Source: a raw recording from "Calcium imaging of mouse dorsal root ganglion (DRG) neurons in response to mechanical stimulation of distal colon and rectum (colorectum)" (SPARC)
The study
The authors record mouse dorsal root ganglia (DRGs), ex vivo but still connected to the distal colon and rectum, to study which neurons respond to mechanical and chemical stimulation of the colorectum, and in which ganglia they lie.

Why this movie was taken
It is one of many recordings, one DRG each, not chosen for what it shows. T13 ganglion, mouse 20201009, saline group (other mice are in a zymosan group). VGLUT2 sensory neurons express GCaMP6f (brighter when calcium rises); widefield. Stimulus, from the file name: graded colorectal distension (steps from 15 to 60 mmHg); onset times not recorded. Only a small share of a ganglion's neurons serve the colon. Left: fluorescence as deposited, reduced in size. Right: same field, aligned, showing each spot's rise over its baseline relative to its surroundings (black none, white 7%), lightly smoothed in space and time; one contrast throughout. It hides changes shared by the whole field; focus shifts, movement or debris can light it up, and rings or crescents during shifts are probably dust. 175 frames, one kept in 7 of 1225, so brief events can be missed. No time stamps (complete recordings of this series last about 30 to 35 s); scale not recorded.

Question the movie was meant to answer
Do any cells in this ganglion change in calcium signal during colorectal distension, and if so which, when and how often?

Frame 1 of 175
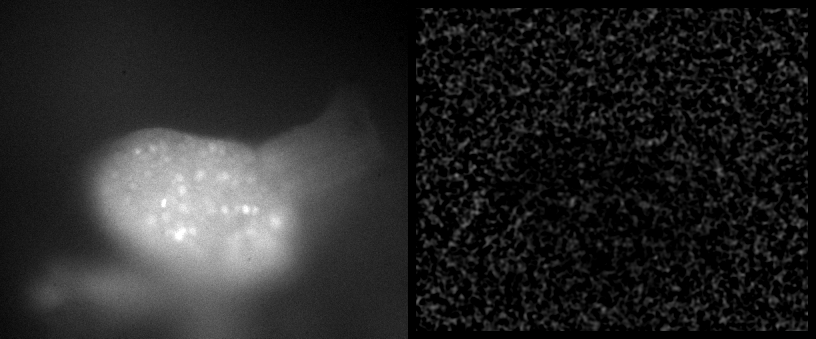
The T13 ganglion holds the cell bodies of sensory neurons, each sending one branch to the periphery and another to the spinal cord. The paler tissue leaving one end of the ganglion is probably a nerve or root carrying these axons. In mice, thoracolumbar ganglia are known to supply the colon largely through the lumbar splanchnic nerves. When the colorectal wall stretches, mechanically gated channels in the endings depolarise them, and spikes travel along the axon. Spikes that invade the cell body open voltage-gated calcium channels, and GCaMP6f brightens, rising quickly and decaying over some hundreds of milliseconds or longer. Graded distension therefore asks which few neurons are wired to the gut and whether they have low or high pressure thresholds.

For now the ganglion appears to be at rest. A few dozen somata stand out from a diffuse glow, which comes from out-of-focus neurons and axons in this widefield view. Their steady brightness need not mean firing: it may reflect more GCaMP6f, higher resting calcium, a position nearer the focal plane, or damage. In the change map no soma-shaped rise stands out from the noise inside the ganglion, so no neuron is detectably responding yet. Whether distension has begun cannot be told from this frame.

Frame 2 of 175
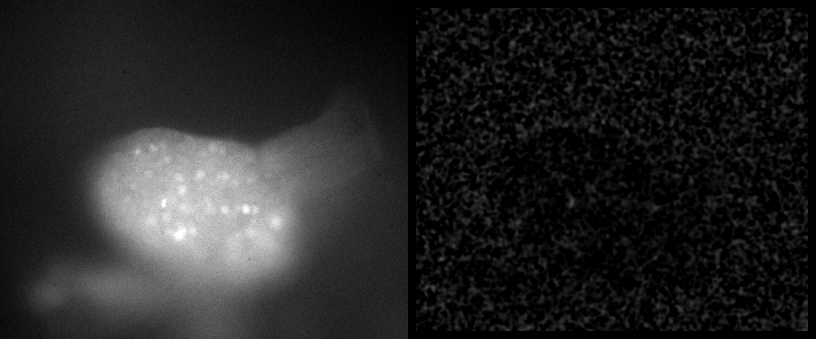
The ganglion stays quiet over this interval: the same somata stand out at about the same brightness, and no neuron shows a calcium rise clear enough to call a response. The weaker speckle across the whole change map, outside the tissue as well as in it, is noise and not a fall in activity.

One place is worth following. A faint, compact spot in the map lies over the small, bright soma toward the middle of the ganglion, on the side away from the pale nerve or root. It is only slightly above the flicker, and the soma itself looks unchanged. It could be the start of a small transient from a few spikes, but noise or a slight shift of a bright, sharp-edged cell would look similar. A real response should grow or recur in that same soma. Silence elsewhere fits either a colon not yet distended or neurons that do not serve it.

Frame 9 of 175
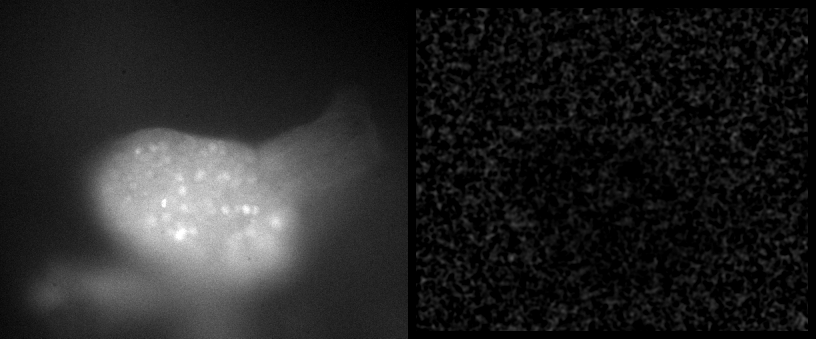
The ganglion's neurons remain without a detectable response over roughly the next second or so, judging from the usual length of these recordings. The small bright soma flagged earlier does not develop a transient: its faint spot fades gradually, reaching the flicker by the current frame, while the soma itself shows no matching change in raw fluorescence. A fading this smooth could be the tail of a GCaMP6f signal after a few spikes, but the ganglion also settles slightly at the end of the interval, and without growth or recurrence the soma cannot be counted as a responder.

A weak, diffuse patch sits at the ganglion's rim, on the side away from the nerve or root, through most of the interval and a little more distinctly at its end. No distinct soma lies there, and the patch stays close to noise. A slight movement of the ganglion's edge is the likelier cause, although a deep, out-of-focus neuron could also look blurred. The other bright somata hold steady, so their brightness still looks like a resting property and not a response to distension.

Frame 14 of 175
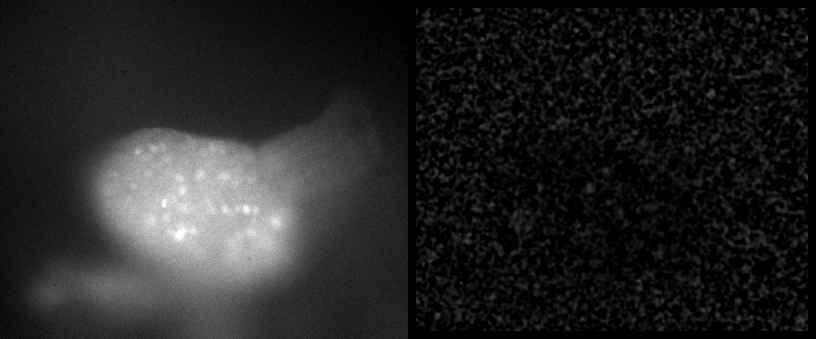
The ganglion still shows no convincing response, but one neuron may be starting a slow, small calcium rise. In the change map, a faint compact spot sits over a moderately bright soma in the middle of the ganglion, close to the small bright soma flagged earlier, and it stays in place through several consecutive kept frames. Noise tends to move about, so this persistence favours a real change, perhaps from sparse spiking. However, the spot is not clearly growing, and the soma looks unchanged in raw fluorescence. Equally bright specks come and go over the nerve or root and even outside the tissue, so its size alone proves nothing.

The diffuse patch at the rim also lingers without sharpening into a cell, which still suits slight tissue movement or drift better than firing. The other somata hold steady, so no group of neurons has been recruited, as a distension step reaching colonic afferents here might do.

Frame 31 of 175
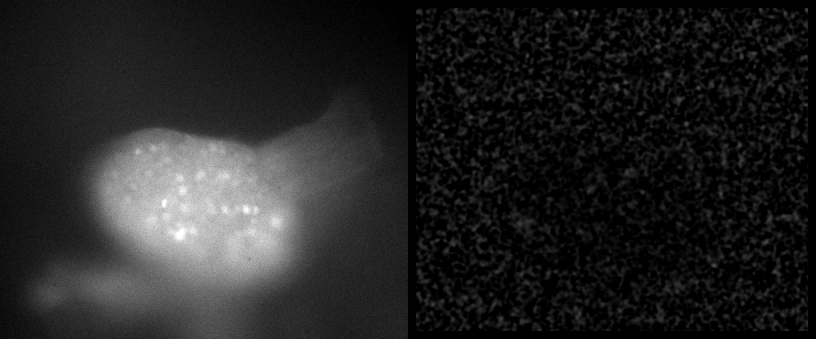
A neuron in the half of the ganglion nearer the nerve or root probably begins a slow calcium rise at the very end of an otherwise quiet interval of roughly three seconds. A faint spot appears over or beside a moderately bright soma there and stays in place through about the last three kept frames. It is little above the flicker, so a few spikes, noise or slight movement could each explain it. Growth in the same place would be the test.

The moderately bright soma in the middle of the ganglion, noted last time as perhaps starting a slow rise, does not build: its faint spot lingers close to the flicker and weakens a little. A signal that was faintly present from the start and only wanes suits slow drift, focus change or bleaching better than firing. The weak patch at the rim away from the nerve or root behaves much the same way, still without a cell's outline.

Elsewhere the silence lasts longer than a single GCaMP6f transient, so sustained firing in the other in-focus neurons is unlikely, though isolated spikes could fall below the noise. Either the colon is not yet stretched to their thresholds, or few of these neurons supply it.

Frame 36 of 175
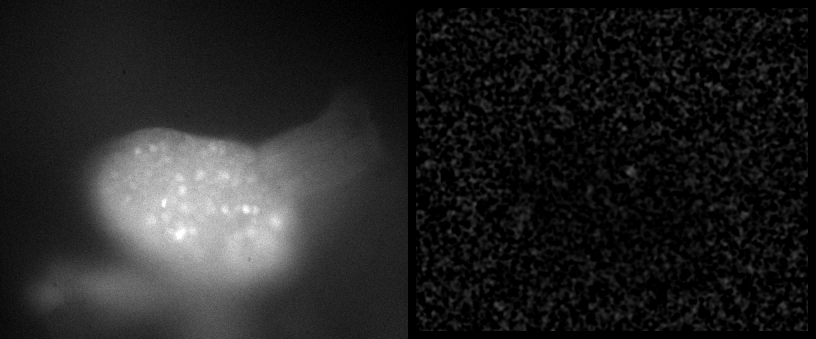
The candidate neuron's slow calcium rise continues, making it the best candidate for a response so far. Its compact spot, in the half of the ganglion nearer the nerve or root, over or beside a moderately bright soma, strengthens and holds in the same place through the last few kept frames, roughly a second of recording. Noise rarely builds like this, and the spot has no ring or crescent to suggest dust.

The rise has reached about 3% against the surrounding tissue, too small to see by eye in the raw fluorescence. A gradual build suits low-rate firing, with each spike adding calcium before the last has cleared, perhaps in a colonic afferent as pressure increases. A blurred, deeper cell or slight local movement could look similar. No other soma joins it, so if distension has begun, it is recruiting very few of these neurons. Further growth, followed by decay, would strengthen the case.

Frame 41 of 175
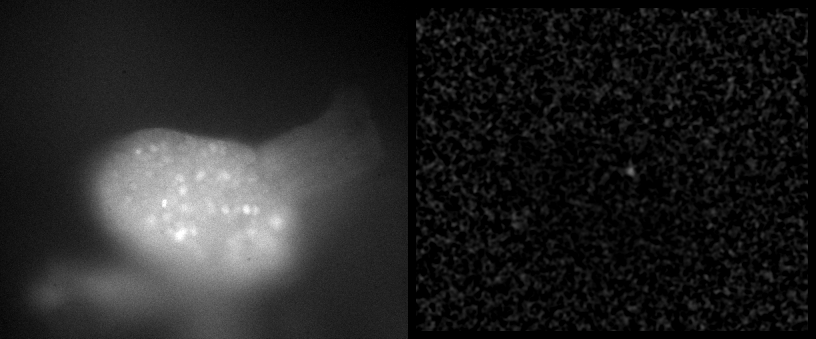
The candidate neuron's calcium rise continues, which strengthens the case for a real response. Over about another second, the spot in the half of the ganglion nearer the nerve or root stays on the same moderately bright soma and becomes brighter and more compact, peaking at the end of the interval. It has now lasted about two seconds, unlike the earlier specks, which faded within a few kept frames.

GCaMP6f would largely decay between widely spaced spikes, so a slow climb without visible decay suggests continued low-rate firing that keeps calcium entering the soma. A slowly adapting stretch-sensitive afferent could behave this way during maintained or increasing distension, but spontaneous firing would look the same while the stimulus onset is unknown. Slow local drift of this soma remains possible, though its neighbours show no matching change. The rise is still only a few percent, and no second neuron joins it. The weak patch at the far rim lingers without becoming cell-like.

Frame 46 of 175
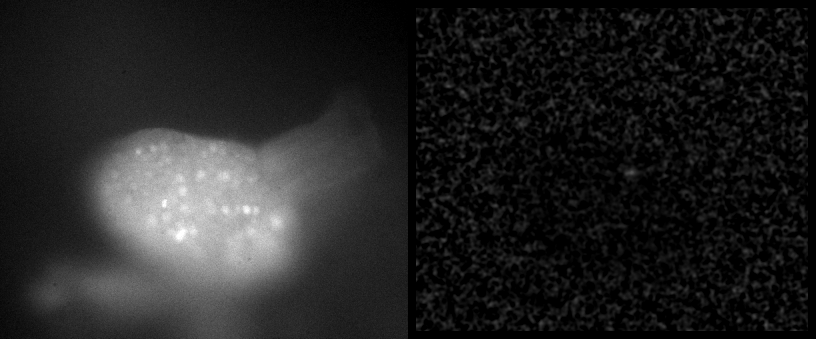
The candidate neuron's calcium falls from its peak but stays well above rest, so the cell has only partly cleared what it took in. Its spot, on the same soma in the half of the ganglion nearer the nerve or root, holds near its peak for about one more kept frame. It then dims over roughly half a second, and levels off at more than half of its peak by the end. The fall is quicker than the climb, as expected if spikes accumulated calcium gradually and then became sparser, leaving pumps and buffers to clear part of it at a pace GCaMP6f can follow.

The afferent may be adapting to a held stretch, the pressure may have changed, or spontaneous firing may have slowed; without stimulus times these cannot be separated. The ganglion also shifted slightly just before the peak, so a small contribution from movement is possible. No other neuron responds, and the patch at the far rim fades. Whether this soma now returns to rest or rises again is the useful test.

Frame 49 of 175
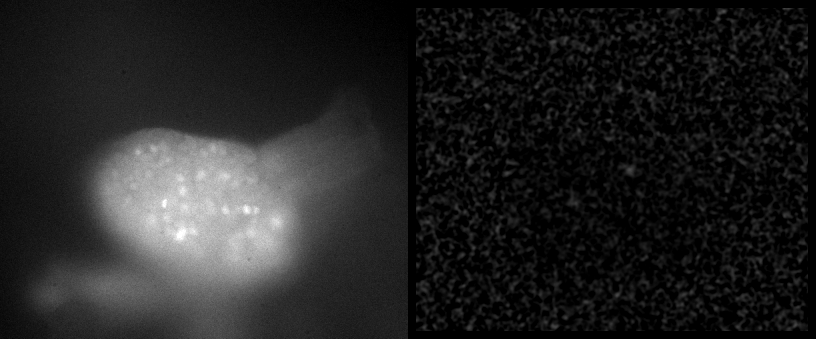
The candidate neuron's calcium has not returned to baseline: after the earlier fall, its decay has stalled at more than half of the peak. Over roughly half a second, its spot stays on the same soma in the half of the ganglion nearer the nerve or root, varying only within the flicker. GCaMP6f would be expected to lose much of its remaining signal in that time if spiking had stopped, so the plateau suggests that the afferent still fires, perhaps as a slowly adapting ending under held stretch. Slow calcium clearance or a slight lasting shift of the soma could leave the same residue, and there is no second climb yet.

The small bright soma flagged at the start also has a faint spot in the last two kept frames. This might be a few spikes, but it barely exceeds the noise, and its sharp edges make it sensitive to movement. No other neuron is recruited.

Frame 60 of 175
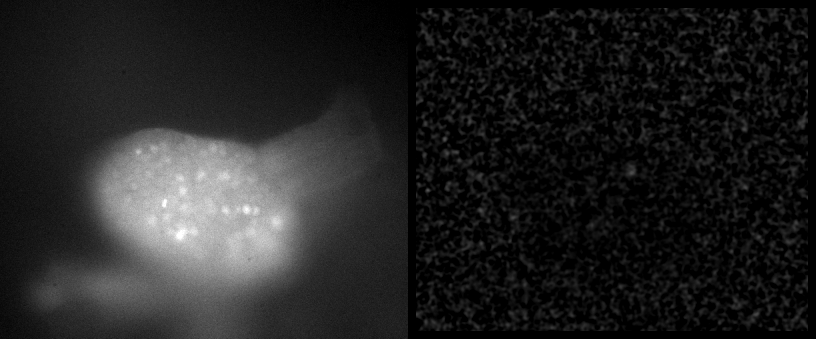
The candidate neuron's calcium stays raised throughout, dipping only in part and never returning to rest. Over about two seconds, the spot on this soma, in the half of the ganglion nearer the nerve or root, holds at first, sinks close to the flicker around the middle, shows again once or twice, and is compact in the current frame. At its lowest the soma is still about 2% brighter against its surroundings than before the rise began, roughly half of the first peak.

This looks like one continuing response that waxes and wanes, not a finished transient followed by another. An afferent that keeps firing slowly, at a rate that drifts up and down, would hold GCaMP6f above rest in this way. Held stretch, a new pressure step or spontaneous firing could each drive it. A small lasting displacement of the soma could also leave an offset, though its neighbours show none.

The small bright soma keeps only a faint trace near the flicker, so it is still unproven, and no other neuron is recruited.

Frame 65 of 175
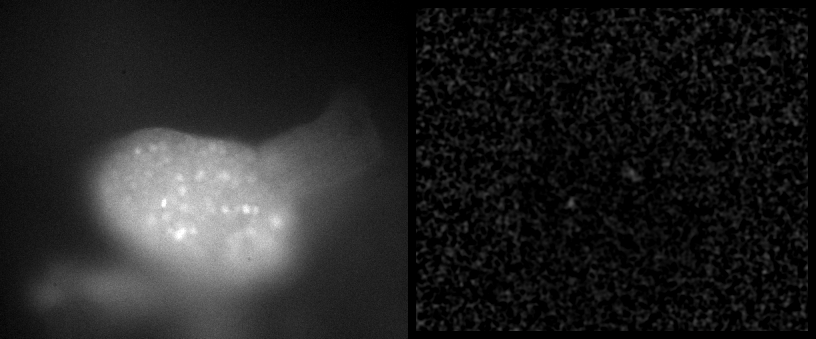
The candidate neuron's calcium stays raised for about another second. Its spot, on the same soma in the half of the ganglion nearer the nerve or root, persists through every kept frame without clearly growing, at rather more than half of the first peak. A low plateau suits intermittent spikes that replace calcium about as fast as the cell clears it, as a slowly adapting afferent might do under stretch. By the end, however, the spot is broader and drawn out to one side, which could mean a neighbouring cell or slight displacement.

The small bright soma also lights up again, faintly at first and then compactly in the last few kept frames. This third appearance makes sparse firing more plausible, and it starts a little before the ganglion makes a small, abrupt shift at the end of the interval. The change is only one or two percent, though, and imperfect alignment would show first at such a sharp-edged cell. It remains a possible responder, and whether distension drives either neuron is still unknown.

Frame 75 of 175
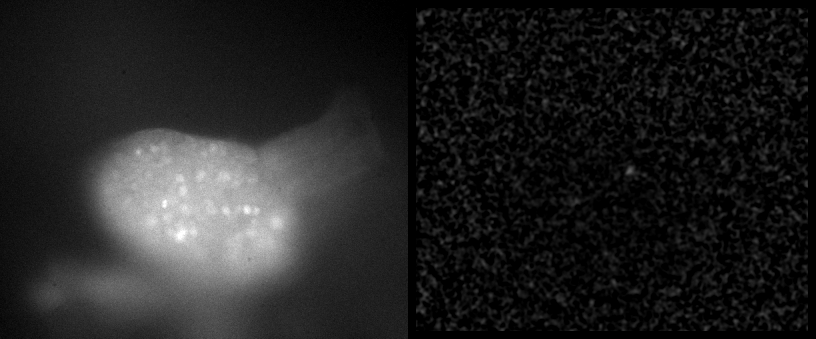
The candidate neuron's calcium climbs to a second crest, as high as the first, on top of a signal that had never returned to rest. Over roughly two seconds its spot, in the half of the ganglion nearer the nerve or root, strengthens and tightens until the soma is about 4% brighter against its surroundings than at the start. It then dims by about a quarter and holds, still plainly raised, to the current frame. The drawn-out shape seen last time does not last, so a responding neighbour now looks less likely. Crests on a raised plateau suit firing that speeds up and slows down without stopping. Colonic afferents can fire this way under stretch, but so can spontaneously active neurons.

The small bright soma stays raised for about the first second, then fades toward the flicker. Both cells dim at about the same time, and the ganglion shifts abruptly just before the crest and partly back again as they dim. Movement could therefore exaggerate this crest, although shared drive is also possible. Only the candidate stays clearly raised afterwards, which argues against movement as the whole cause. The small soma remains a possible, weaker responder, and no third neuron joins.

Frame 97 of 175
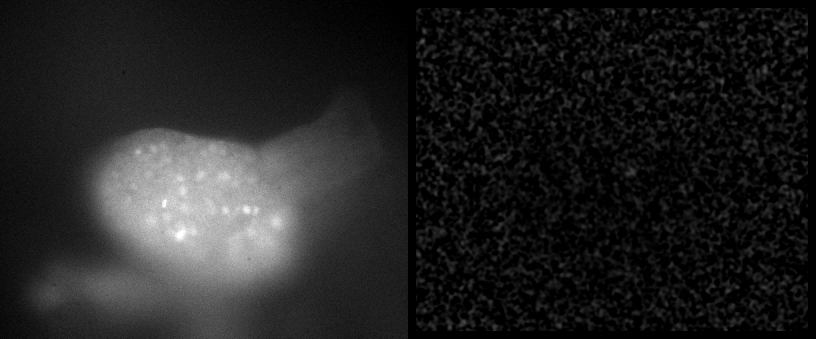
The candidate neuron's calcium reaches a further crest and then drops, but it is still above rest at the end. Its spot, on the same soma in the half of the ganglion nearer the nerve or root, strengthens soon after the previous frame and holds for roughly two seconds at about the height of the earlier crests. It then falls within less than a second to about half of that, and stays there, faint but present, to the current frame.

The crest suggests repeated spikes replacing calcium as fast as the soma clears it; the drop suggests that firing then slowed. The level that remains could reflect continued sparse spikes or slow clearance. Since its first climb this soma has been raised for roughly twelve seconds or more, with three crests, which makes sustained but uneven firing more likely than a chance shift. A slowly adapting mechanosensitive colonic afferent could fire this way as pressure is stepped or held, but without stimulus times spontaneous activity remains equally open.

The small bright soma shows no further rise, which weakens its case as a responder, and no other neuron is recruited.

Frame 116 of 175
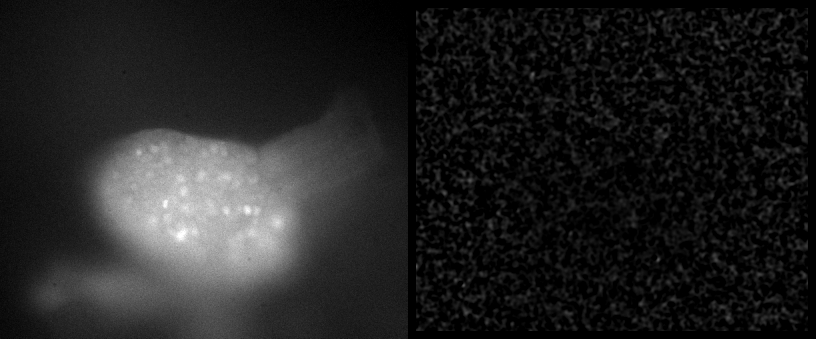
The candidate neuron returns to baseline for the first time since its rise began, so its long calcium response is over. The faint spot on this soma, in the half of the ganglion nearer the nerve or root, sinks into the flicker over a little more than a second and does not return over the remaining two seconds or so. The soma has therefore cleared its calcium and is probably no longer firing at a detectable rate, though isolated spikes could be missed. An ending that adapted to held stretch, a fall in pressure or a pause in spontaneous firing would all look like this.

The ganglion shifts several times over this interval, most abruptly in its second half. The small bright soma shows a weak spot again, beginning as the tissue first moves, which favours movement as part of its signal. A compact spot also flashes near the ganglion's nerve end for about three kept frames, just as the ganglion jumps to and fro. No bright soma lies there, so it is more likely a movement artefact than a brief burst. The candidate was already declining before the largest shift, so its fall is not simply displacement. A tiny persistent speck near the ganglion's lower edge coincides with a dark dust particle, so it is not a neuron.

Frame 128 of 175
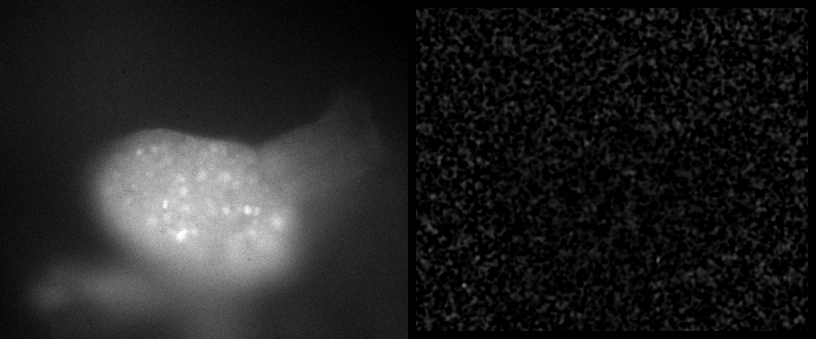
The ganglion stays nearly quiet for roughly another two seconds, with two weak signals worth following. Midway, a diffuse patch appears in the half of the ganglion nearer the nerve or root. It is broader than a soma, has no outline and lasts about four kept frames. Flicker or slight movement could cause it, but so could a deeper, out-of-focus neuron: in a separate recording of this same ganglion in another layer, the one clear responder lies at almost exactly this place. One faint event cannot settle this.

The candidate neuron remains close to baseline for most of the interval, then shows a faint compact trace again in the last kept frame. Its pause has lasted about four seconds or slightly more, so its firing had probably stopped or become too sparse for GCaMP6f to report. An adapted ending, lower pressure or a pause in spontaneous firing would all fit. The small bright soma fades to the flicker. The two sharp specks that persist, near the ganglion's lower edge and outside it, match dust particles.

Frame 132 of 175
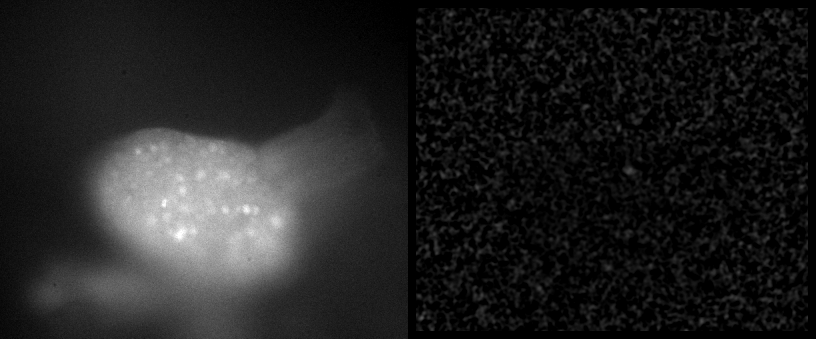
The candidate neuron begins another calcium rise after a pause of a little over four seconds. Its compact spot is back on the same soma, in the half of the ganglion nearer the nerve or root. The faint trace of the previous frame stands out by the next kept frame and holds its place through the remaining ones, just over half a second.

Renewed spiking would let calcium enter faster than the soma clears it, so the earlier quiet now looks like a pause and not a lasting stop. An afferent responding to a new pressure step could do this, but so could an intermittent spontaneous firer. The rise is about 3% against the surrounding tissue, too small to see by eye in the raw fluorescence. The ganglion makes an abrupt small shift within the interval, but the trace was there before it, and neighbouring bright somata do not light up, so movement is unlikely to be the whole cause. The small bright soma stays silent, and no other neuron joins.

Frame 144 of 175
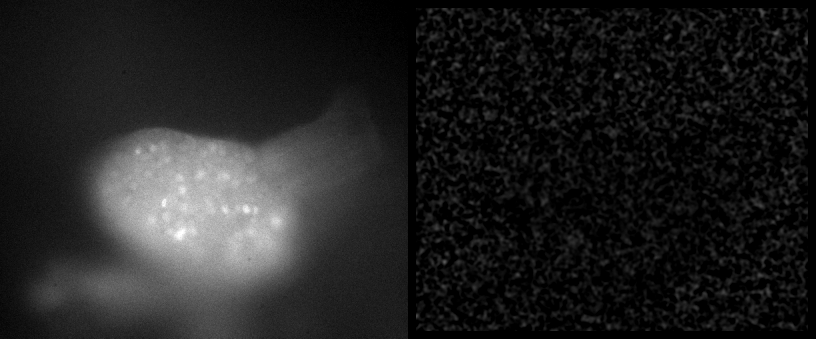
The candidate neuron completes this second, shorter calcium response. Its spot, on the same soma in the half of the ganglion nearer the nerve or root, peaks within about half a second, dims by about a third, recovers briefly to a slightly lower peak, and then sinks quickly into the flicker, where it stays for the last half second or so. The dip and partial recovery suggest two small groups of spikes, with the soma clearing some of its calcium between them, although changes this weak lie near the noise.

This event has lasted about three seconds, far shorter than the first, and it reached a slightly lower level. It again ended without a held rise. Return to the same soma favours firing over chance movement, and the tissue keeps its new position while the signal falls, so the last shift cannot by itself explain the rise. Fresh pressure steps could drive each response, but a spontaneous firer would look the same. The small bright soma shows at most a trace within the flicker, and no other neuron is recruited.

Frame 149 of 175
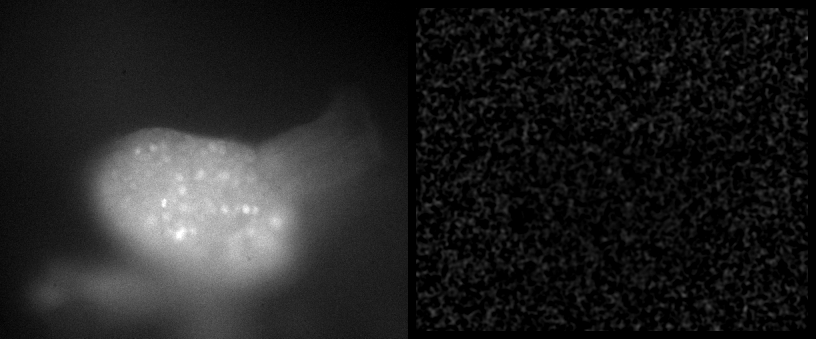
The ganglion is quiet for about another second, as the candidate neuron's calcium finishes falling to its baseline. No distinct spot returns to its soma in the half of the ganglion nearer the nerve or root, and the last trace fades within the interval, without the plateau that followed the first crest of its long response. The soma has probably cleared its added calcium and is firing too sparsely, if at all, for GCaMP6f to report.

The small bright soma shows nothing clear of the flicker, and no other neuron is recruited. The flicker is weaker over the bright ganglion than over the dim surroundings, so a rise as large as the candidate's earlier peaks should have been visible; isolated spikes could still be missed. A second of silence is shorter than the candidate's previous pause, so it cannot distinguish a lull in intermittent firing from an adapted ending or a drop in pressure.

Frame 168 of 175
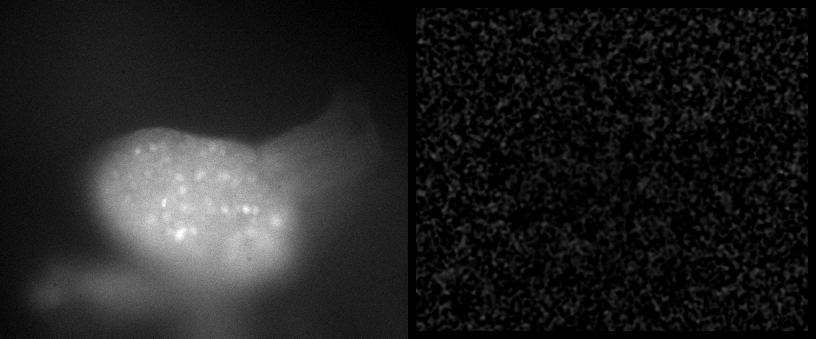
The ganglion stays quiet for roughly another three and a half seconds, and the candidate neuron remains at baseline. No compact spot forms over its soma, in the half of the ganglion nearer the nerve or root, and the small bright soma shows nothing beyond weak flicker. The other somata show no change of their own, only the slow dimming shared by the whole ganglion, probably bleaching, and the change map shows only flicker.

The candidate's silence now lasts about four seconds, similar to its earlier pause. It could therefore be another lull between responses, although an adapted ending or a fall in pressure would look the same. If high pressure is being held at this stage, this neuron is not signalling it with sustained firing strong enough for GCaMP6f to report, and no higher-threshold neuron in this focal plane has joined. Only one soma has so far shown repeated, weak responses, which fits sparse colonic supply but does not show that distension caused them.

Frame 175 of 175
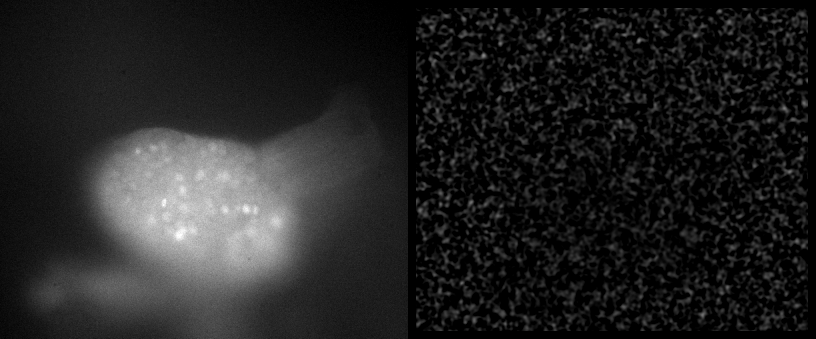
The ganglion ends the recording at rest: over about the last second and a half the candidate neuron stays at baseline, the small bright soma is silent, and no other soma shows a rise. The stronger flicker in the current frame covers tissue and background alike, so it is not recruitment; smoothing probably has fewer frames to average at the end.

The candidate's final silence, now about five seconds, is slightly longer than its earlier pause, but too short to separate another lull from adaptation or pressure release. Across the movie, this one soma shows two weak responses: a long one of roughly thirteen to fifteen seconds that waxed and waned without returning to rest, and a short one of about three seconds. The small bright soma remains unproven, and a deeper neuron may have been seen only as a blur. Sparse colonic supply to T13 could explain so few responders. Without pressure times, neither distension-driven nor spontaneous firing can be assigned, and slight tissue movement is not fully excluded.

